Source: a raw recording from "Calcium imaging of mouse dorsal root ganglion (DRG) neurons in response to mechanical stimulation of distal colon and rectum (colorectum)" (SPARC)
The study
The authors record how sensory neurons in thoracolumbar and lumbosacral DRG respond to mechanical and chemical stimulation of the attached distal colon and rectum, and map where those neurons lie.

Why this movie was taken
It is one of many routine recordings, made per ganglion and stimulus. It shows a live ex vivo T13 ganglion, still connected to the colorectum, from mouse 20201008 (saline group; sex and age not given). VGLUT2 sensory neurons express GCaMP6f (brighter when calcium rises); widefield. The stimulus, read from the file name, is graded distension (steps from 15 to 60 mmHg); onset times are not recorded. "Lyr3" is probably a focal layer, but this is not stated. Left: fluorescence as deposited, reduced in size. Right: same field, aligned, each spot's rise over baseline relative to its surroundings (black none, white 8%), lightly smoothed in space and time; it hides field-wide changes, and focus shifts, movement or debris can light it up. Rings or crescents during tissue shifts are probably dust. One frame in 7 of 1225 was kept (175 frames), so brief events can be missed. No time stamps (complete recordings of this series last about 30 to 35 s); scale not recorded.

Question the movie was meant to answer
Do any neurons in this ganglion change their calcium signal during colorectal distension, and if so, which and when?

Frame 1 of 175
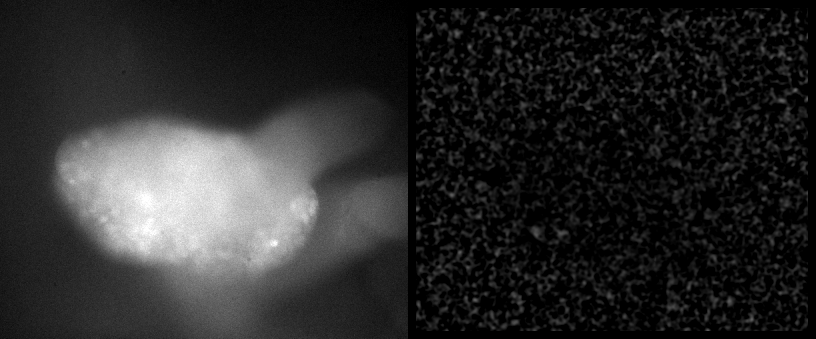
The ganglion holds the cell bodies of sensory neurons whose single axon splits, one branch running to the periphery and the other to the spinal cord. Here it is the bright oval body, with dimmer bundles leaving it that are probably the spinal nerve and dorsal root. Individual VGLUT2 somata stand out mainly along its margins, while neurons deeper in the tissue merge into a shared glow.

Only a small fraction of T13 neurons is expected to supply the colorectum, reaching it through the splanchnic pathway. In such afferents, stretch of the gut wall opens mechanosensitive channels in the endings. Spikes then travel to the ganglion and invade the soma, where voltage-gated channels admit calcium and GCaMP6f brightens. Graded distension asks which neurons are recruited, and whether some respond at low pressure and others only in the noxious range.

At this moment no neuron shows a convincing calcium rise: the relative-rise map is fine speckle, and one faint patch near a bright cluster of somata is too weak to separate from noise. The few brightest cells could have high resting calcium, more indicator or simply better focus, so their brightness alone does not mean they are firing. The ganglion appears to be at baseline, although the pressure now is unknown.

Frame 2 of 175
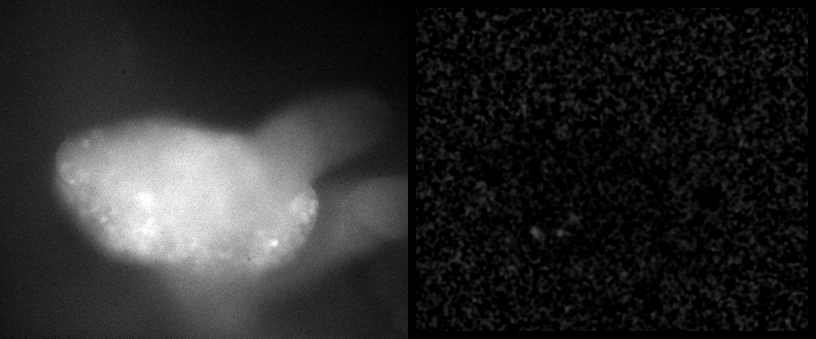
The ganglion stays essentially at rest, with one small area now worth watching. Beside the bright cluster of somata near the ganglion's lower margin, the faint patch noted earlier persists, and one or two similarly small spots now flank it, standing slightly above the surrounding speckle. Persistence at the same place makes pure noise less likely than I first suggested. A few neighbouring neurons may have slightly raised calcium, perhaps from a little ongoing firing. However, the rise is weak, no soma brightens clearly in the fluorescence itself, and a slight shift of bright cells against darker neighbours could produce the same pattern.

The rest of the ganglion and its nerve bundles show no localized rise. The weaker speckle is probably an effect of the smoothing near the start of the record, not neurons quieting. Without onset times, these spots cannot be tied to distension.

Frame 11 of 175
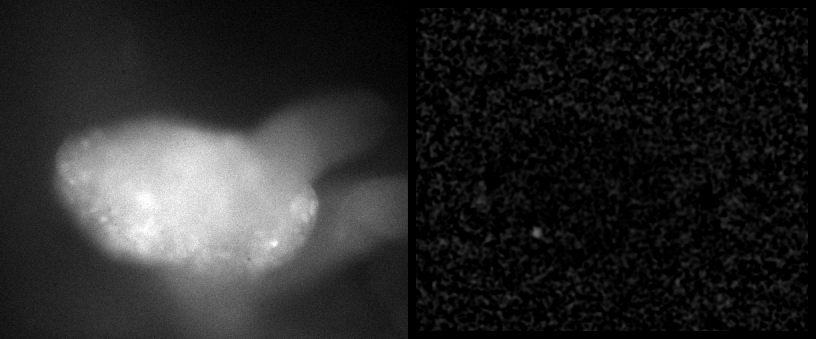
One neuron near the ganglion's lower margin, in the bright cluster, now seems to be raising its calcium while its surroundings stay quiet. Its relative rise dips slightly at first, then builds over roughly a second into a compact, soma-sized spot of about 3%. The flanking spots fade, leaving one candidate. A tissue shift would probably have lit edges on other bright somata too, so movement is unlikely, though a small local focus change remains possible.

A single spike usually gives GCaMP6f a quick rise and decay, so this slower build suggests repeated spikes whose calcium entry outpaces clearance. Glow from deeper neurons dilutes the signal, so the soma rises only slightly against its surroundings in the raw fluorescence.

At about frames 7 to 9 the whole ganglion is nudged very slightly and settles again. The same nudge comes at the same moment in two other distension recordings of this ganglion, so it probably marks the first pressure step reaching the gut. This neuron was already slightly raised before it, which points to ongoing firing at least as much as to a response. It could be a tonically active colorectal afferent or a neuron with no link to the colon.

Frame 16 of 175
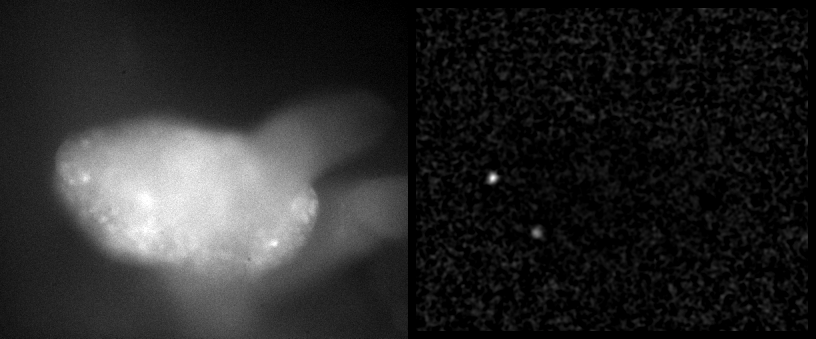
A second neuron has now joined, and this one is convincing. In the group of somata at the end of the ganglion away from the nerve bundles, one cell climbs in just under a second to about 15% above its surroundings in the fluorescence, near the top of the map's 8% scale, and is beginning to level off. Neighbouring somata stay flat, which argues against movement or focus. Such a steep rise probably reflects a burst of spikes invading the soma, with calcium entering much faster than pumps and buffers remove it; the map's smoothing blurs the true onset.

The rise starts roughly 0.6 to 1 s after the slight nudge of the tissue that probably marks the first pressure step. That delay would suit an afferent recruited as the gut wall stretches, although one coincidence is not proof.

The first neuron neither surges nor decays but creeps slightly higher, as would fit continued low-rate firing. The two cells do not share one onset, and only the far-end neuron starts with the apparent step.

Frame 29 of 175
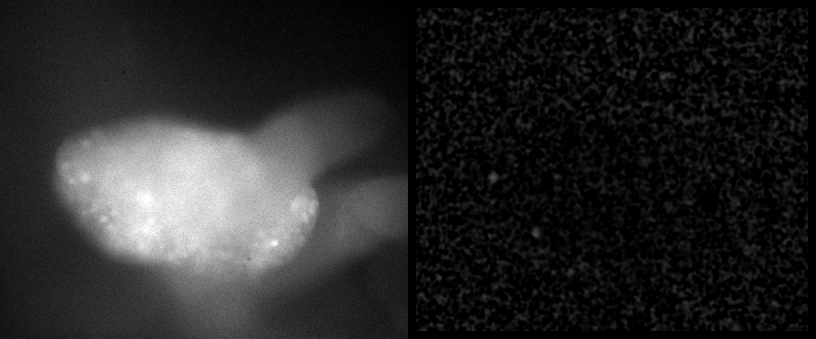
Both active neurons are now returning toward rest, as expected if their firing has slowed or stopped and calcium is being cleared. The neuron at the ganglion's far end stays near its peak for about a second and a half to two seconds, then falls over roughly another second to a faint trace on the map. Its soma dims in the fluorescence too, while neighbouring somata hold steady. A plateau outlasting a single-spike transient suggests a spike train, although smoothing and the display ceiling may flatten the peak. Calcium pumps, exchangers and mitochondria probably then remove the load, with the indicator's own off-rate slowing the visible decay.

The first neuron's smaller rise peaks during the same plateau and fades more gradually, which makes calcium likelier than a focus change. If the step that probably began near frame 7 lasts five seconds, as in published work with this preparation (PMC6513768), pressure is still on while the far-end signal falls. The neuron would then be adapting; splanchnic muscular afferents are known to adapt faster than pelvic ones (PMC6288476). No third neuron is convincingly recruited.

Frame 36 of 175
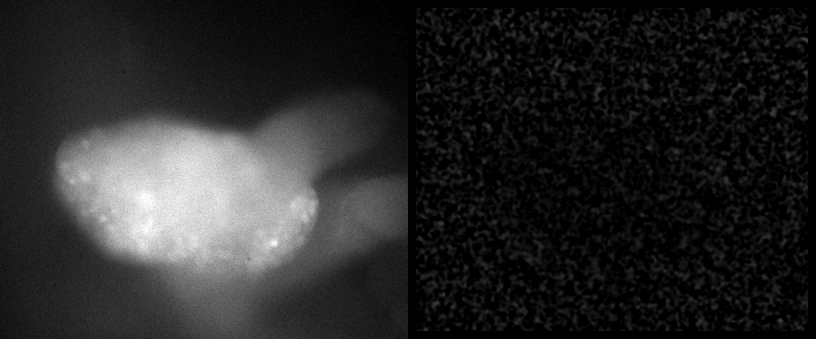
The far-end neuron is still clearing calcium, and the lower-margin neuron has almost settled. The far-end neuron's decline is interrupted by a small rebound at about frames 32 and 33, which could be a few more spikes, and its trace is then lost in the map's speckle. In the fluorescence its soma is still about 6% above its opening level, so calcium has not fully returned to rest. The lower-margin neuron's spot sinks to the level of the speckle.

The rebound falls about where a five-second first step should end, and the tissue moves very slightly there. It could be a brief response to release, but the movement is too small to be sure. Sparse single spikes could still go undetected under this noise and the glow of deeper cells.

Beside the nerve bundles, the large bright cluster stays a smooth dark patch on the map, so it sits slightly below its relative baseline. That is more likely baseline choice or slight defocus than inhibition. No new neuron is recruited.

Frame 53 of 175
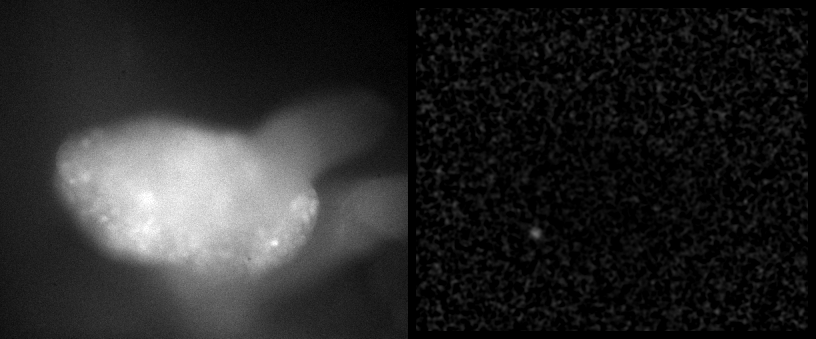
Two neurons become active again after the whole ganglion shifts slightly at about frame 40 and stays displaced. The same shift comes at the same moment in another layer of this ganglion recorded during distension, so it probably marks the second pressure step.

The far-end neuron responds weakly. From about frame 44 its soma alone brightens by some 4 to 5% in the fluorescence and stays raised, while its neighbours do not change. The map barely shows this because its baseline includes the cell's earlier activity. The delay, under a second, suits a small number of spikes evoked by stretch.

The lower-margin neuron rises later, at about frames 50 and 51, and reaches about 40% of the 8% scale within half a second. Its spot lies exactly where the earlier one lay, so it is most likely the same cell firing again. Its soma rises only about 5% in the fluorescence, diluted by deeper glow. This onset comes some two seconds into the apparent step, so a delayed response, a contraction of the gut or spontaneous firing are all possible.

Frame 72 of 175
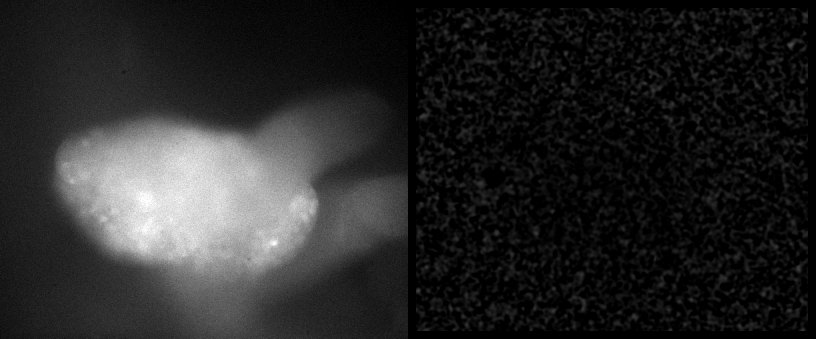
Both active neurons quieten, and the far-end neuron does so around the moment the tissue moves back. The far-end soma holds its weak rise until about frame 60, then falls within about a second to near its opening level. The ganglion returns toward its earlier position at frame 65, about five seconds after the shift that probably marked the second step, so this is probably the release of pressure. The far-end neuron's spikes seem to have stopped by then. The dark patch that now appears over its soma reflects a map baseline that included earlier activity, not inhibition.

The lower-margin neuron's rise is a brief episode. Its spot holds for about a second and a half, weakens over another second, then shows a small second rise at about frames 67 to 69 before fading again. That small rise lies in the same soma and probably reflects a few more spikes, after the apparent release. Its timing therefore does not follow pressure closely. No other neuron convincingly joins.

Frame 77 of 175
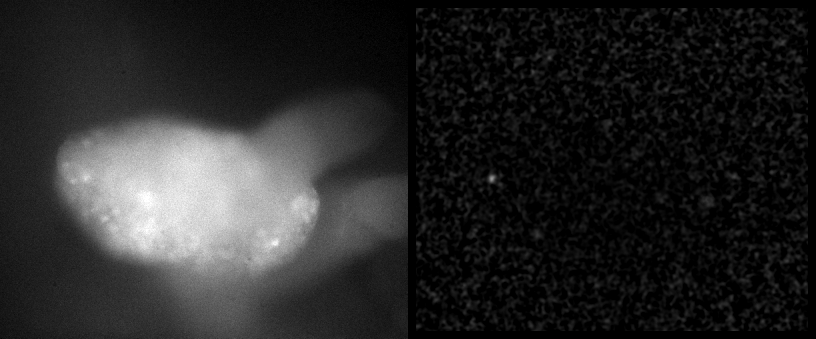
The far-end neuron is firing again, just after the ganglion moves. The whole tissue shifts at about frame 73, more than at the apparent second step, and the far-end soma begins to brighten at frames 75 and 76, about half a second later. A compact rise then reaches roughly half of the 8% scale, and the soma is already about 10% above its opening level in the fluorescence. The shift comes at the same moment in two other distension recordings of this ganglion, so it probably marks a third, higher pressure step. A fresh volley of spikes has probably reopened the soma's voltage-gated calcium channels.

Movement alone would have lit several neighbouring somata, and they stay flat. A faint, broader patch also appears over the large cluster beside the nerve bundles, but it has emerged gradually rather than with the shift. The lower-margin neuron shows only a faint trace, too weak to call a new burst.

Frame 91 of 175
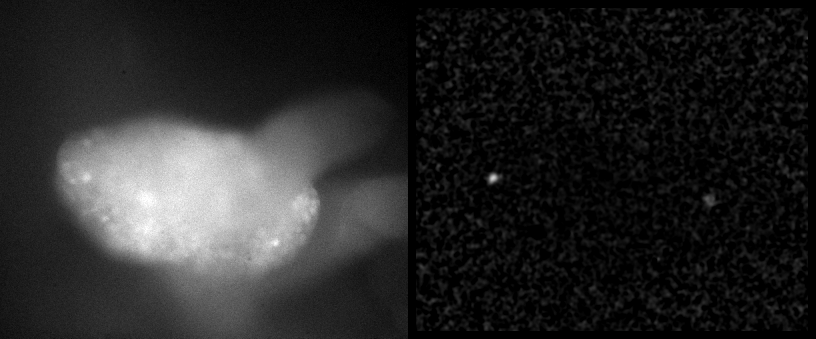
The far-end neuron keeps firing while the ganglion stays displaced. Its soma-sized rise reaches near the top of the scale in about 0.6 s, holds for more than a second and a half, then eases only slightly. In the fluorescence it sits about 15% above its opening level, much as in the first episode and about twice the weak response after frame 44. The sustained plateau probably needs continuing spikes to replace the calcium being cleared. The slight easing suggests mild adaptation. Because it begins with the shift and holds with it, mechanical drive from a third pressure step is now more likely than spontaneous firing.

In the large cluster beside the nerve bundles, the faint patch becomes more compact and reaches perhaps a third of the scale. This belongs to a slow, steady brightening of one soma, about 6% since the start of the record, while neighbouring somata hold level. Calcium may be accumulating slowly, and the climb does not follow the pressure steps; local refocusing remains an alternative. The lower-margin neuron's trace disappears.

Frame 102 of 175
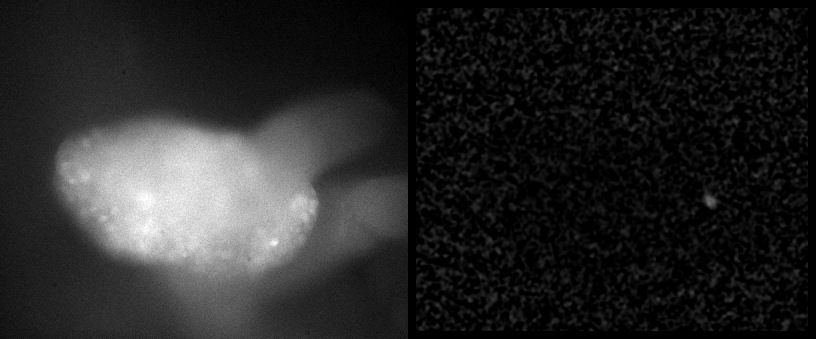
The far-end neuron's response ends as the ganglion moves back. Its calcium holds until frame 97, then falls by half in about 0.8 s and is lost on the map by frame 102, while its neighbours show no matching fall. The tissue returns to its earlier position at about frames 97 and 98, some five seconds after it shifted, which probably marks release of the third step. The calcium fall starting with that return suggests the spikes stopped when the stretch ended. The last part of the fall is partly hidden by the map's baseline, because the soma still sits about 6% above its opening level in the fluorescence.

In the large cluster beside the nerve bundles, the candidate strengthens modestly to perhaps 40% of the scale and ignores the apparent release. This could be calcium building in one neuron under low-rate firing that is not driven by distension. Local drift remains possible, although neighbouring somata do not change with it.

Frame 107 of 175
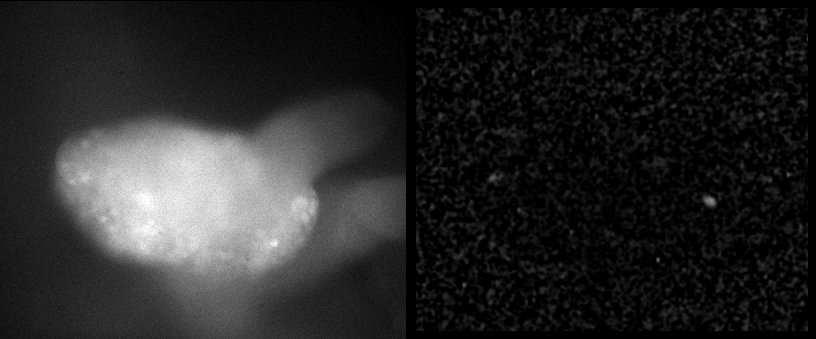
The far-end neuron may be starting another episode. The ganglion begins to move again at frames 105 and 106, and a faint, soma-sized rise appears in the far-end neuron only at the end of the interval, reaching perhaps a third of the scale. The movement starts at the same moment in two other distension recordings of this ganglion, so it probably marks a fourth pressure step. Renewed spiking could produce the rise, but pinpoint specks light up elsewhere at the same time. Those specks are smaller than somata and are probably dust or edges, so this rise needs to grow or persist before it counts as firing.

Beside the nerve bundles, the candidate in the large cluster holds its signal, becoming slightly brighter, to around 40 to 50% of the scale. Its soma is now about 7% brighter in the fluorescence than at the start, while its neighbours are not, which makes slow calcium accumulation more plausible than local refocusing. The lower-margin neuron stays quiet.

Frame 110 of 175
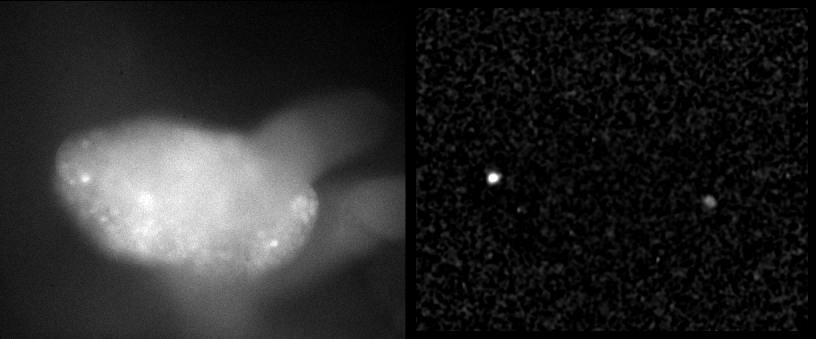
The far-end neuron is firing strongly again. Its calcium climbs from a trace past the top of the 8% scale within about 0.4 s, and by frame 110 its soma stands about 24% above its opening level in the fluorescence, while adjacent somata do not change. Movement or focus would hardly produce this. It probably reflects a dense spike volley, with voltage-gated calcium entry far outpacing clearance. It exceeds the roughly 15% of the earlier strong episodes, and the delay after the tissue moves is shorter, within about 0.4 s. Both would suit a higher distension step, although some residual calcium from the last episode may add to the size.

A second neuron, near the middle of the lower margin, responds briefly at the same onset. Its soma jumps by about 4% at frame 108 and falls back over about half a second, as one or a few spikes would. It could be a neuron that fires at the start of strong stretch, but a single brief event alongside tissue movement is not proof. In the cluster beside the nerve bundles, the candidate's signal simply holds.

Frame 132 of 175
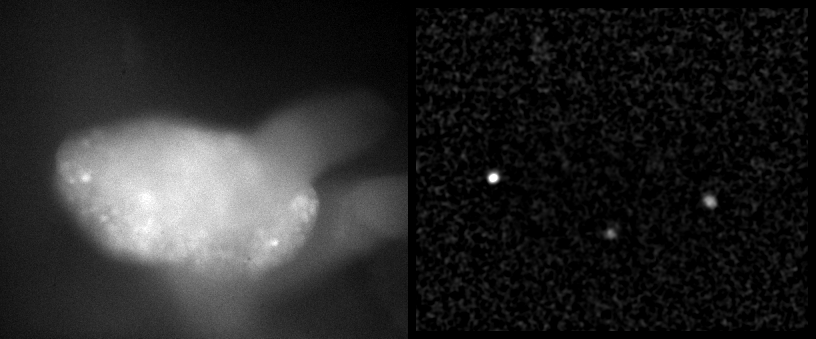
The far-end neuron now fires in a sustained way. Its soma stays about 25% above its opening level for roughly four seconds, beyond the map's ceiling, and eases only slightly near the end. Continuing spikes must probably keep replacing the calcium that pumps and exchangers remove. The ganglion trembles slightly throughout this discharge and steps back at about frames 130 and 131, some five seconds after the movement began. This is probably the fourth and strongest pressure step, with the neuron firing almost without adaptation for as long as it lasts.

Beside the nerve bundles, the candidate continues its slow climb to perhaps two-thirds of the scale, confined to about one soma. It shows no step with the apparent pressure change, so whatever drives it is probably not distension.

The neuron near the middle of the lower margin fires again over the last second, with one small rise at about frame 129 and a larger one by 132, reaching half of the scale. It lies closer to the bundles than the lower-margin neuron and is another cell, at the same spot that rose briefly at frame 108. Its second rise comes as the tissue steps back, so it is not simply driven by pressure.

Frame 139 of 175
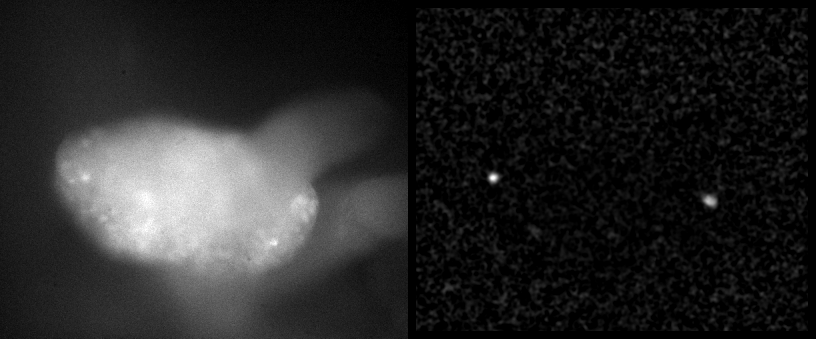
The far-end neuron's long discharge is winding down after the ganglion has settled back. Over about 1.4 s, its soma falls from about 23% to 16% above its opening level, and its spot on the map contracts until only the centre is near the ceiling. Clearance now exceeds calcium entry. The decline starts around the apparent release of pressure, so the main drive has probably gone, but it is slower than after the third step. A larger calcium load, or a few spikes continuing after the stretch, could explain this.

The neuron near the middle of the lower margin gives only a brief response. Its rise peaks at frames 132 and 133, fades, and is lost within about a second, as a short spike train would.

Beside the nerve bundles, the candidate instead keeps or slightly increases its signal, which argues against a field-wide focus change. A faint patch appears in the lower-margin neuron at the end, too weak so far to count as firing.

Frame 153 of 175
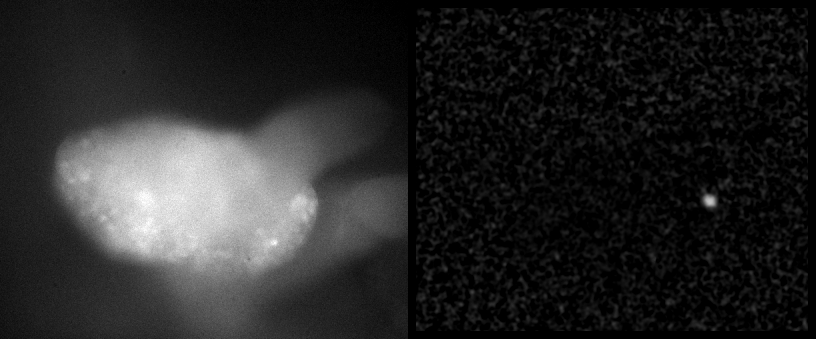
The far-end neuron's calcium drains away in a smooth taper after its long discharge. Its soma falls from about 16% to 6% above its opening level over nearly three seconds, and its spot on the map sinks to half scale within about a second and is lost by the end. Overall it takes about three seconds to halve after the apparent release of pressure, against less than one after the third step. A larger calcium load being cleared, sparse spikes after the stretch, or both would give this slower course.

The faint patch along the lower margin grows into a soma-sized rise of about a third of the scale, lasts roughly a second and a half and fades. It lies exactly where the lower-margin neuron lit up before, so it is probably the same cell giving a weak spike train. It starts about a second and a half after the tissue settled back, so pressure in the gut is not its immediate cause.

Beside the nerve bundles, the candidate becomes rounder and slightly brighter, still confined to about one soma. It climbs on after the others recover, so slow calcium accumulation unrelated to the steps, or local drift, remains the choice.

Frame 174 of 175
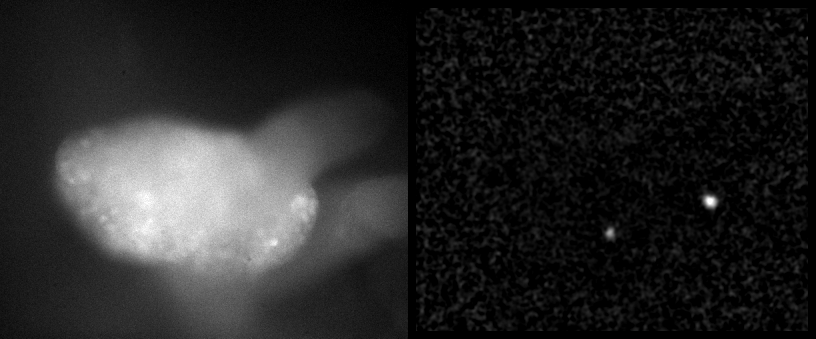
Two neurons give brief activity although the ganglion now lies still. The neuron near the middle of the lower margin rises by about 3.5% at frames 161 to 163, then jumps within half a second to almost 9% above its surroundings by frame 170, and drops by nearly half over the next 0.6 s. Both rises lie in the same soma that was active around frames 108 and 132. This looks like repeated short spike trains, stronger than before, with the soma only faintly visible through the glow of deeper cells.

The far-end neuron shows two small transients of about 4%, near frames 159 and 164, while its neighbours stay flat. These probably reflect a few spikes each, far weaker than its earlier discharges.

All this comes more than five seconds after the last apparent pressure step ended. After-discharge, a contraction of the colon or spontaneous firing could produce it.

Beside the nerve bundles, the candidate climbs to near the map's ceiling. Its soma is now some 13% brighter than at the start relative to its surroundings, while the somata around it have not brightened. Field-wide focus change is unlikely; slow calcium accumulation or a very local drift remain.

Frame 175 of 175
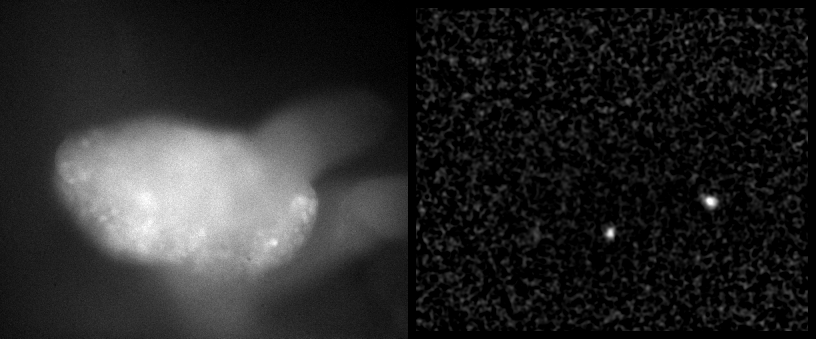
The neuron near the middle of the lower margin is firing again as the record ends, so its episode is unfinished. Its signal rebounds within about 0.2 s, and the soma nearly doubles its rise in the fluorescence, from about 4.6% to 8.6% above its quiet level. New spikes have probably added calcium before the last load was cleared. Background speckle also strengthens in this last frame, probably because the smoothing has fewer frames to average, but the jump is well above the frame-to-frame noise at this soma.

The lower-margin neuron may also be starting to rise, though a single final frame cannot show it. The candidate beside the nerve bundles stays near the ceiling without recovering, and the far-end neuron is quiet.

Overall, the far-end neuron gives the strongest evidence of activity. It rises after each of the four tissue shifts that probably mark pressure steps, weakly after the second and most strongly after the fourth. The other active cells do not follow those shifts consistently. Such sparse responses would suit the small colorectal population in T13, but a pressure record would be needed to confirm the steps.

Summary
T13 sensory neurons carry spikes from peripheral endings toward the spinal cord. Spikes invading the soma admit calcium through voltage-gated channels, and GCaMP6f reports it. Times assume about 0.2 s per kept frame.

The ganglion itself shows when the gut was probably distended. It shifts slightly near frames 7, 40, 73 and 106 and moves back about five seconds after each of the last three shifts (the first return is barely visible). The shifts near 7, 73 and 106 recur at the same frames in two other distension recordings of this ganglion, and the one at 40 in one of them. Published work with this kind of preparation used four five-second steps of 15, 30, 45 and 60 mmHg (PMC6513768).

Most of the ganglion stays quiet. The far-end neuron, away from the nerve bundles, rises within about a second of each shift: to about 15% above its opening level at the first, 7 to 9% at the second, 15% at the third and 25% at the fourth. It declines before the first step should end, but holds through the third and fourth and falls after them. A lower-margin neuron gives weaker rises near 2–6 s, 10–13 s and 28–30 s. A neuron near the middle of the lower margin fires briefly near 22, 26 and 32 s, and more strongly from 34 s to the end. Beside the bundles, one soma brightens almost in a straight line through the whole record.

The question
Yes, probably for one neuron. The far-end neuron changes its calcium at frames 11–36, 44–61, 75–102 and 107–153, each time after a shift that probably marks a pressure step, while neighbouring somata stay flat. It is therefore a likely distension responder. Responding at the first step would fit a low threshold, but its weak second response leaves the class unsettled. A cell at the same place in another focal layer responds strongly at the fourth step and irregularly at the lower ones.

The lower-margin neuron (1–30, 50–70, 139–149) and the mid-margin neuron (108, 128–136, 161–163, 168–175) do change their calcium, but several of their rises fall outside the apparent steps. They are active, not proven responders. The slow soma beside the bundles ignores the steps. The steps are inferred from tissue movement, not from a pressure record, and weak or deep responders may be missed.

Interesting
1. The far-end neuron's response is largest at the apparent fourth step, with the shortest delay, and starts to fall before the first step should end. This could be graded coding of pressure, but the weak second response breaks the order. Adaptation after the first step, or an irregular threshold, could explain that; splanchnic muscular afferents are known to adapt faster than pelvic ones (PMC6288476). I am fairly confident of the sizes and less so of the cause. Synchronized pressure and randomized steps would test it.

2. One soma beside the bundles brightens by about 15% over the record, while its neighbours do not brighten and the ganglion dims slightly. It could be slow calcium accumulation in a single cell, perhaps a stressed or tonically firing one, or a very local drift. My confidence in the brightening is high, in its cause low. A calcium-independent marker or a recording of its spikes would decide.

3. The mid-margin neuron fires at the start of the apparent fourth step, around its end, and most strongly more than seven seconds later. It may sense contraction of the gut after distension rather than stretch, or fire spontaneously. I am confident of the timing, but a few events in one cell allow coincidence. Recording colonic motility together with calcium, and longer records without stimulation, would test this.

